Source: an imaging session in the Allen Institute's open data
# Visual cortex pauses after each image and dips after an impatient mouse's licks

This mouse could not wait. Trained to lick when a picture changed, it also licked about every four seconds when nothing had changed, and even when the screen was blank. Its primary visual cortex (V1) kept the same time. While the animal sat still, much of the recorded population grew quieter about a second after each lick and recovered before the next.

A faster pattern ran inside that slow one. Almost every time a picture vanished in front of the quiet mouse, cells at every depth paused together and then rebounded, about a hundred of them strongly. That rebound nearly disappeared when the mouse ran or made one of its impatient licks. The upper layers of V1 thus seem to move between a resting mode and an active mode, and can switch from one picture to the next.

## The circuit and the experiment

Signals from the visual thalamus enter V1 mainly in layer 4 and pass up to layers 2 and 3. Layer 1, at the surface, holds a sparse population of inhibitory neurons among axons from other brain areas and from arousal systems.

The Allen Institute imaged this column in a five-month-old male mouse, in eight planes from 42 to 310 µm deep, each 400 µm wide and sampled 9.5 times a second. The 1,597 cells described here run from layer 1 to about the top of layer 4, judging by depth. Excitatory and inhibitory neurons alike carried a fast calcium indicator, jGCaMP8s, tethered to ribosomes to keep it in the cell body. Nothing in the recording tells the two classes apart. Activity is given as the percentage change in fluorescence, ΔF/F.

For an hour, a natural image flashed for 250 ms every 750 ms. Now and then it changed to another of eight images, and a prompt lick earned water. About 3% of flashes were left out. Five minutes of blank grey screen came before and after the task, and a movie came last. In this protocol, a session of this type introduces new images to a trained mouse, although the records do not confirm that this was its first sight of them.

The mouse caught 99 of 102 changes, typically in 0.33 s. It also aborted 834 of 957 trials by licking early, with a median of 3.7 s between these false alarms. Early licks postponed the next change, so a typical image repeated 37 times. Below, "quiet" means such repeats when the mouse was neither running nor licking. Its running was slow, typically 6 cm/s.

## Each image excites about a fifth of cells, and state sets how strongly

The basic visual responses were conventional. At least one image excited 63% of cells by more than 5% ΔF/F, typically two images of the eight, and responses began about 40 ms after onset. The population identified the image on 99% of held-out flashes. The movie reliably drove 52% of cells, including 42% of those that no image excited.

A cell's response to an effective image averaged 8% ΔF/F on quiet repeats, 12% on repeats that drew a false alarm, 16% during running and 25% when the image had just changed. The change response was nearly as large when the mouse was not running, and did not decline measurably over the hour. Adaptation to the repeated image probably explains most of the advantage of a change.

Averaged over all cells, a quiet repeat added only 0.9% ΔF/F, and two of the images actually lowered the mean. Inhibition probably cancels much of what a well-worn image excites.

## The end of an image makes the column pause

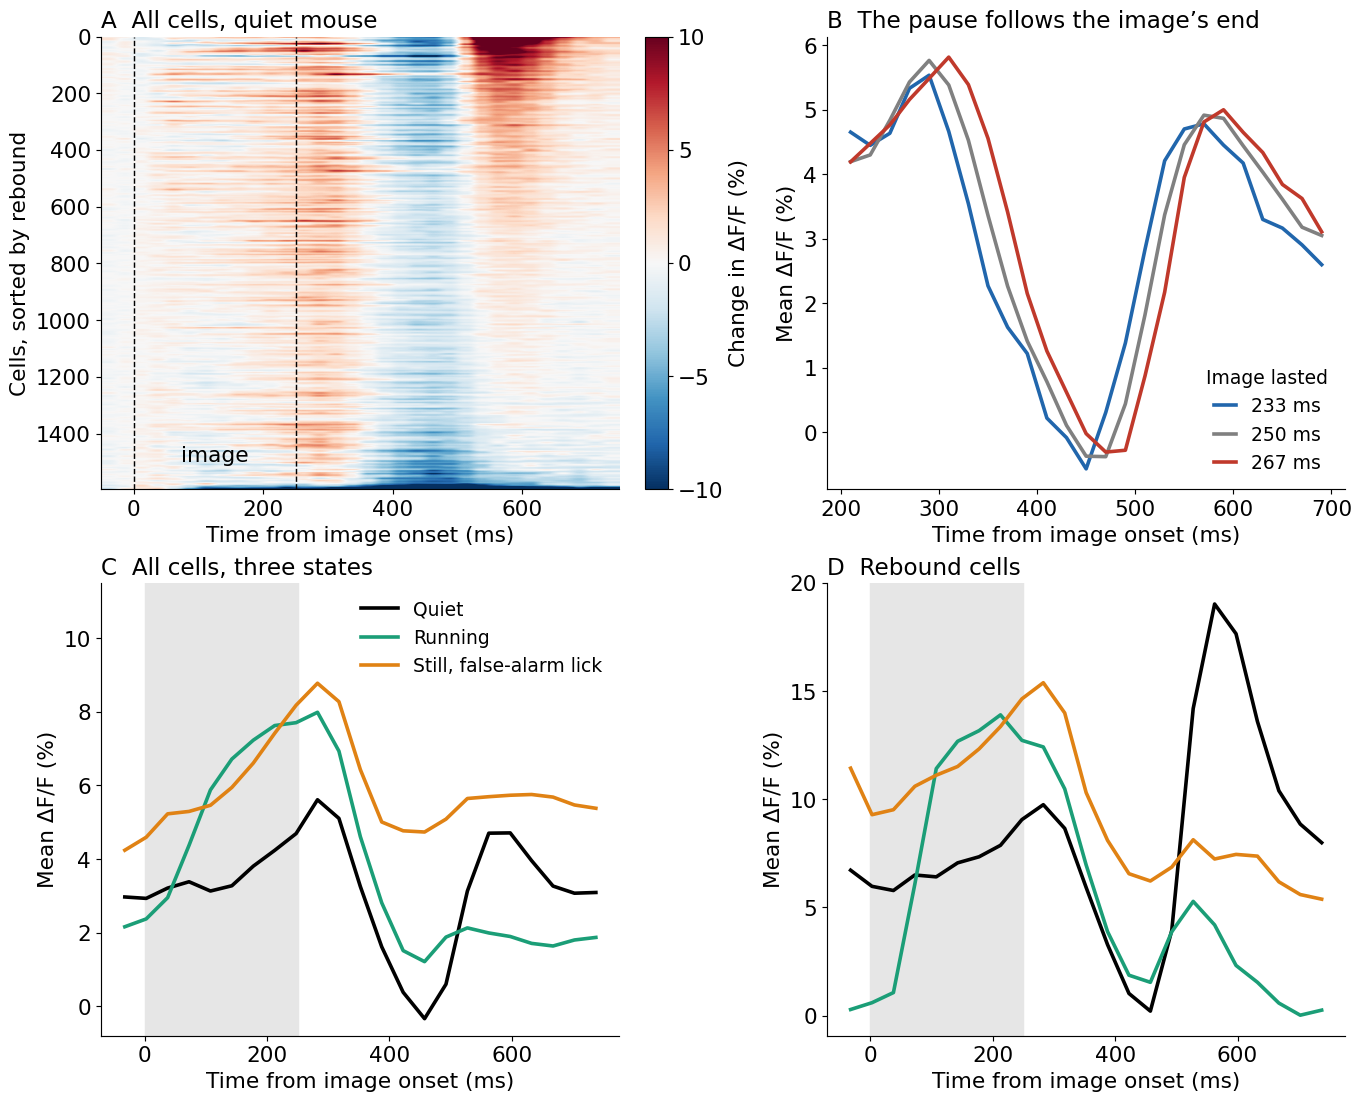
The most widespread event in the quiet mouse came after the picture had gone (panel A). Mean activity peaked just after the image ended, then fell to a trough 215 ms after its end, 3.1% ΔF/F below the level before the image. This was more than the fading of a response. Of all cells, 64% dropped significantly below their earlier level and only 2% stayed above it. Cells that no image excited paused just as often.

Activity then rebounded by 4.3% ΔF/F, peaking 325 ms after the image ended. The upswing appeared on 91% of 2,212 single flashes, against 48% of random moments on the blank screen. It followed all eight images, including the two that suppressed the population, and neither pause nor rebound occurred in its usual form when a flash was omitted.

An accident of the display shows what triggers it. Some flashes lasted one video frame less than intended and some one frame more. Lengthening the image by 33 ms delayed the pause and rebound by 30 ms (95% interval 25 to 34 ms; panel B). The circuit times this event from the image's disappearance.

Stray screen light cannot explain a dip and recovery that both happen on constant grey. Background glow from surrounding tissue shares the pattern, but in 77% of cells the dip was larger in the cell body than around it.

The 280 ms from peak to rebound equals one cycle at about 3.6 Hz. Other work describes a 3 to 5 Hz rhythm in mouse V1 that visual stimuli can evoke and that reduces responsiveness (Einstein and colleagues, 2017), and ties it to the loop between thalamus and cortex (Nestvogel and McCormick, 2022). A reasonable guess is that the loss of the image sets off one cycle of that loop: a spell of inhibition, then a rebound burst from the thalamus.

Two things fit less well. No clear second cycle followed, even when an omission left room for one. And similar rhythms have been linked to familiar stimuli (Gao and colleagues, 2021), whereas this rebound was full-sized within the first two minutes of supposedly new images.

## A hundred cells rebound strongly, but only at rest

Most cells simply recovered from the pause, but over a third significantly overshot their earlier level. About a hundred, 6% of the population, did so by more than 5% ΔF/F. These rebound cells were the strong end of a continuum and supplied about a quarter of the population's upswing. A cell's overshoot was a stable trait, correlating at 0.94 between separate halves of the flashes.

Rebound cells were scattered across the field, and 98 of the hundred lay at 125 µm or deeper. They cared little which picture had ended: 91 overshot after at least seven of the eight. They were nonetheless strongly visual, answering image changes about twice as much as other cells.

The rebound depended on behaviour (panels C and D, where grey marks the image). The population's upswing of 4.3% ΔF/F shrank to 0.4% during running, even as image responses doubled. In rebound cells, the 16% upswing seen on held-out quiet flashes dwindled to a small, earlier bump.

The switch did not need sustained running. When the sitting mouse licked at a repeat, activity no longer dipped below its starting level and the upswing was only 0.9%. The nearer the lick, the weaker the rebound. It was 0.3 to 0.6% when the lick came within 450 ms of image onset, 2.9% when it came at 600 to 750 ms, and full-sized when it came later.

Tongue movement alone was not responsible. While the mouse sat drinking its reward, about two seconds after a change, the rebound was back at 4.0%, whereas a twitch of the body with no lick roughly halved it. What suppresses it seems to be the launch of an action, or the arousal that goes with it. Brief depolarisation of thalamic cells would prevent rebound bursts and could explain this, but the thalamus was not recorded. The dependence on state is also sharper than that of the rhythm Einstein and colleagues described, which occurred at both high and low arousal.

## A slow dip follows licks, even on a blank screen

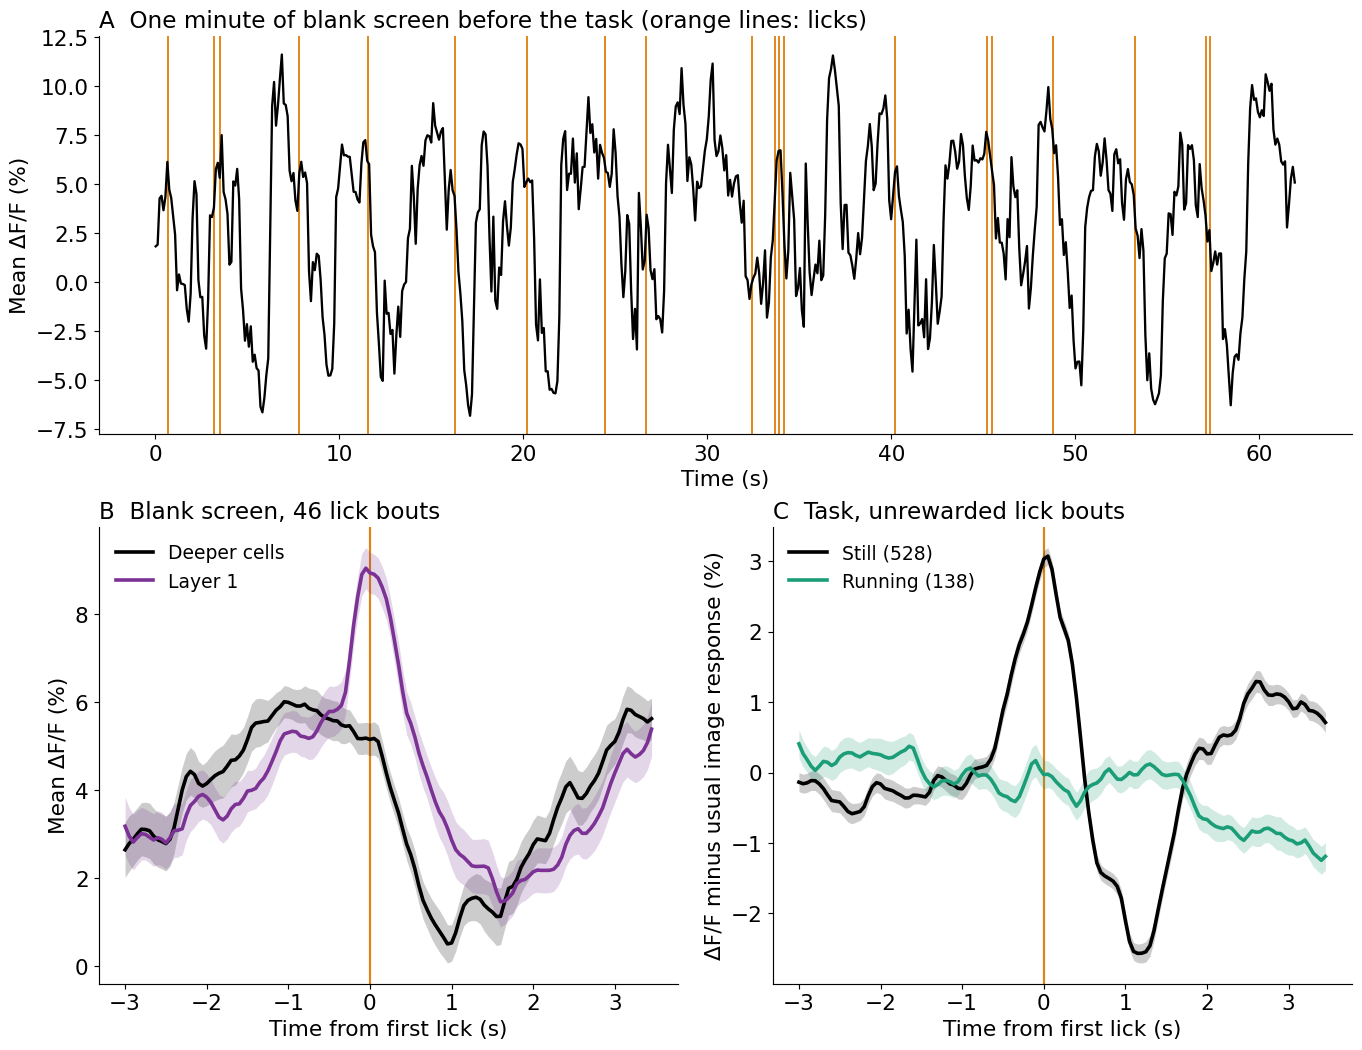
Before the task began, the mouse was already licking every 4.4 s, and the population's strongest fluctuation had a matching period of about 4.5 s (panel A). Activity fell from 5.7% ΔF/F in the second before a lick to 1.2% about a second afterwards (panel B). The climb before each lick was mostly recovery from the previous dip. When the mouse waited longer than 4.5 s, activity stayed nearly level, at 5.1 to 5.6%, through the last three seconds.

The fall followed 40 of 46 lick bouts and was twice the largest obtained by shifting the lick times at random. It was significant in about half of cells, while 0.4% rose. Firing inferred from the calcium signal dropped by about 40%. After the task the mouse made only nine bouts in five minutes, and power at this rhythm fell fivefold, although activity still dropped after each of the nine.

The dips continued beneath the flashing images (panel C). Around 528 false alarms by the sitting mouse, activity rose 3.1% ΔF/F above its usual course at the lick and sank 2.6% below it just over a second later. The rise came mainly with the image that drew the lick, whose response was larger and whose pause was shallower. Ninety-one percent of cells took part in the fall. Those that fell most during the task tended to be those that fell most on the blank screen (correlation 0.46).

Licks made while running brought no such cycle, which argues against a mechanical artefact of licking. A body twitch accompanied most licks, but larger twitches brought, if anything, smaller falls. The dip may not be specific to licking, since nine twitches on the blank screen with no detected lick were followed by one about half as deep. Changes in blood volume could contribute some dimming, but in three quarters of cells the cell body dimmed more than its surroundings.

V1 gave little sign of deciding when to lick. With time since the last lick held equal, activity before a flash barely predicted a false alarm, scoring 0.55 where 0.5 is chance and 1 is perfect. The score reached 0.67 in the first 200 ms of the image, but slight wheel movements may already have begun by then. More likely, each brief action brings V1 a signal from elsewhere that lowers its activity for a second or two, and regular licking strings these dips into a rhythm. Running may hold that signal steady, leaving nothing to cycle.

## Layer 1 follows action, and deeper cells follow repeated images

On the blank screen, layer 1 did something the rest of the column did not. Its activity jumped about 0.3 s before the tongue reached the spout. Seventeen of its 53 cells (32%) rose at the lick, against 4% of deeper cells. Layer 1 jumped as much at the nine twitches without a lick, so it probably follows movement or arousal in general. Across all depths, 63% of the lick cells were also excited by running, compared with 13% of cells overall.

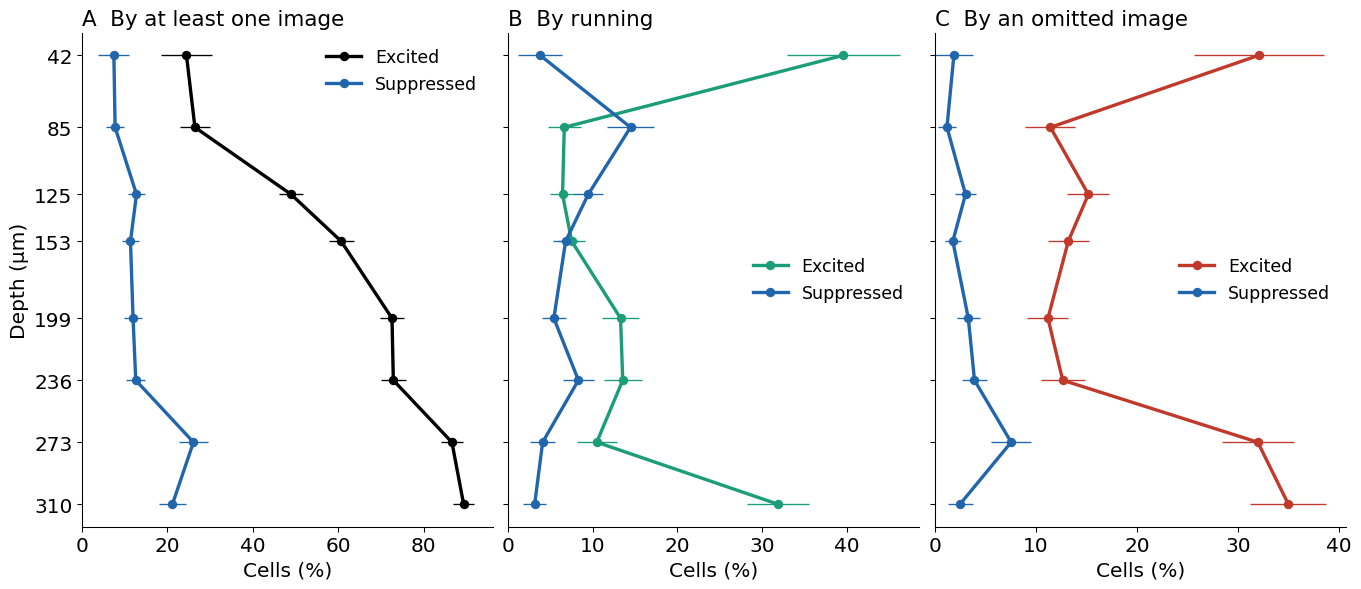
Over all flashes, nearly all of them repeats, images excited only about a quarter of cells in the top two planes, but 89% at 310 µm (panel A). The gradient survived allowance for the noisier signals at depth, running from 30% to 79%. It was much shallower for a changed image, which excited 40% of layer 1 cells and 56% of the deepest cells within 190 ms, well before the typical lick. Layer 1 thus answers a new picture promptly but largely ignores a well-worn one.

Running had a different profile (panel B). It clearly excited 40% of layer 1 cells, only 6 to 8% between 85 and 153 µm, and 32% in the deepest plane. At 85 µm, just beneath layer 1, it suppressed twice as many cells as it excited.

Neither running-sensitive band needed images. Running raised the excited cells of layer 1 by about 9% ΔF/F both in the task and on the blank screen, and those at 310 µm by 9% and 7%, though the mouse ran for under a minute on the blank screen. The other deep cells depended more on the screen: running lowered them by 3% when it was blank and left their average unchanged among images. Running therefore seems to reach a subset of cells at both depths by a non-visual route, besides amplifying image responses.

Two known pathways could supply layer 1. Acetylcholine from the basal forebrain excites its interneurons through nicotinic receptors (Alitto and Dan, 2013), and frontal cortical axons in layer 1 of V1 are active with licking (Broom and colleagues, 2022). It is tempting to think that layer 1 then inhibits the column and causes the trough after each lick. The order of events fits, but layer 1 cells fall into the trough too, so a shared loss of drive is just as plausible.

## A missing image releases a largely different set of cells

When a flash was left out, 18% of cells increased their activity and 3% reduced it. Excited cells made up about a third of layer 1 and of the two deepest planes, but only 11 to 15% in between (panel C above). Part of the deep excess reflects the larger signals there.

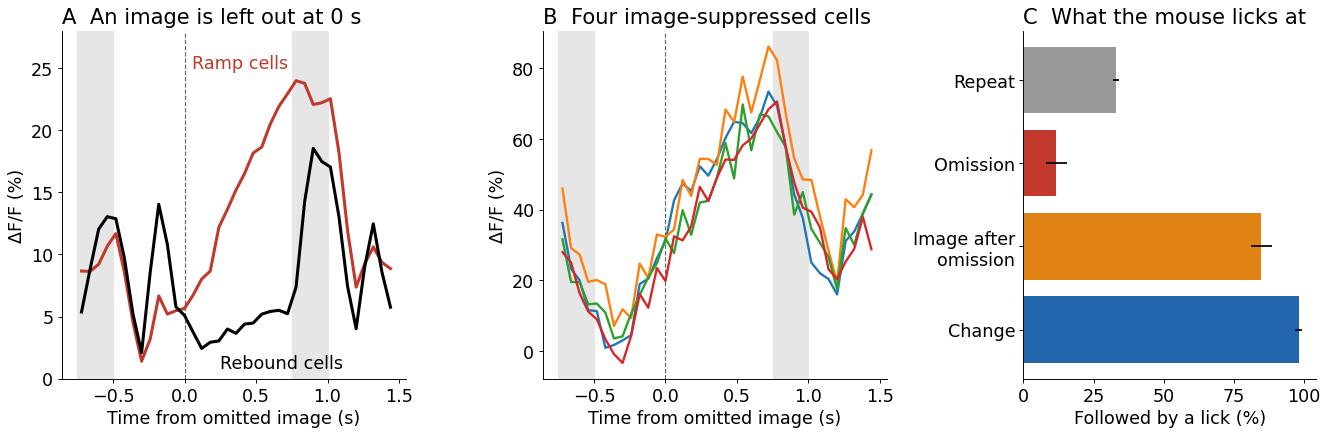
The response was a steady ramp until the next image, with no burst at the moment the missing one was due (panel A). The 159 strongest ramp cells climbed by 15% ΔF/F on held-out omissions. They ramped whether the mouse ran or sat, and whether or not it went on to lick. Ramp cells and rebound cells overlapped only modestly. Once their rebound had faded, 9 of the hundred rebound cells climbed during omissions, where chance would give 17.

The ramp averaged 20% ΔF/F over its last 300 ms, well above the 8% these cells showed on a long blank screen. When the flashes stopped for good, they held about that high level for five to ten seconds before subsiding. That single event suggests release from an inhibition that the image stream keeps renewing, with a slowly fading overshoot. It does not require a precise prediction of when the next image is due.

A handful of cells were extreme, and four between 125 and 199 µm are picked out in panel B. Each was suppressed by at least seven of the eight images, began climbing in the ordinary gap between flashes, and gained a further 35 to 42% ΔF/F during an omission. This is the known signature of VIP interneurons, which inhibit other inhibitory cells, but it was reported for familiar images and was largely absent with new ones (Garrett and colleagues, 2020). These four may be another cell type, or VIP cells that treat a long-repeated new image as familiar.

The mouse withheld its lick during the gap and spent it on the next picture (panel C). At least 1.8 s after its last lick, it licked at 33% of ordinary repeats, 12% of omissions and 85% of images following an omission. Those images evoked 14% ΔF/F in responsive cells, against 8% for quiet repeats, and the response was nearly as large when no lick followed. An animal that detects change by a surge in V1 activity would make exactly this mistake.

## Activity without images bears a faint trace of image tuning

On the blank screen, the largest shared pattern was a common rise and fall involving about 95% of cells. It held only 5 to 7% of the variance in single cells.

Beneath it lay a weak likeness to the image responses. After the task, cells with similar image preferences correlated at 0.046, against 0.029 for cells with dissimilar ones, counting only pairs more than 40 µm apart. The patterns that distinguish the eight images accounted for 1.2% of the remaining blank-screen variance, against 0.45% with cell identities shuffled.

That figure was 1.2% both before and after the task. An hour with these pictures left no detectable imprint by this measure. The likeness probably reflects existing connections or shared inputs among similarly tuned cells.

## What one session can say

These measurements come from one column in one unusually impatient mouse. The timing of the pause, the identity of the rebound cells and the coupling to licks each rest on hundreds or thousands of events. Their causes remain inferences. The thalamus was not recorded, no cell's type is known, and the films of the eye and face were not examined, so blinks or eye movements could contribute around licks. The clearest test would be a thalamic recording in the same task. Bursts should appear about 250 ms after each image ends, as the upswing begins, and should vanish on the flashes at which the mouse licks in vain.

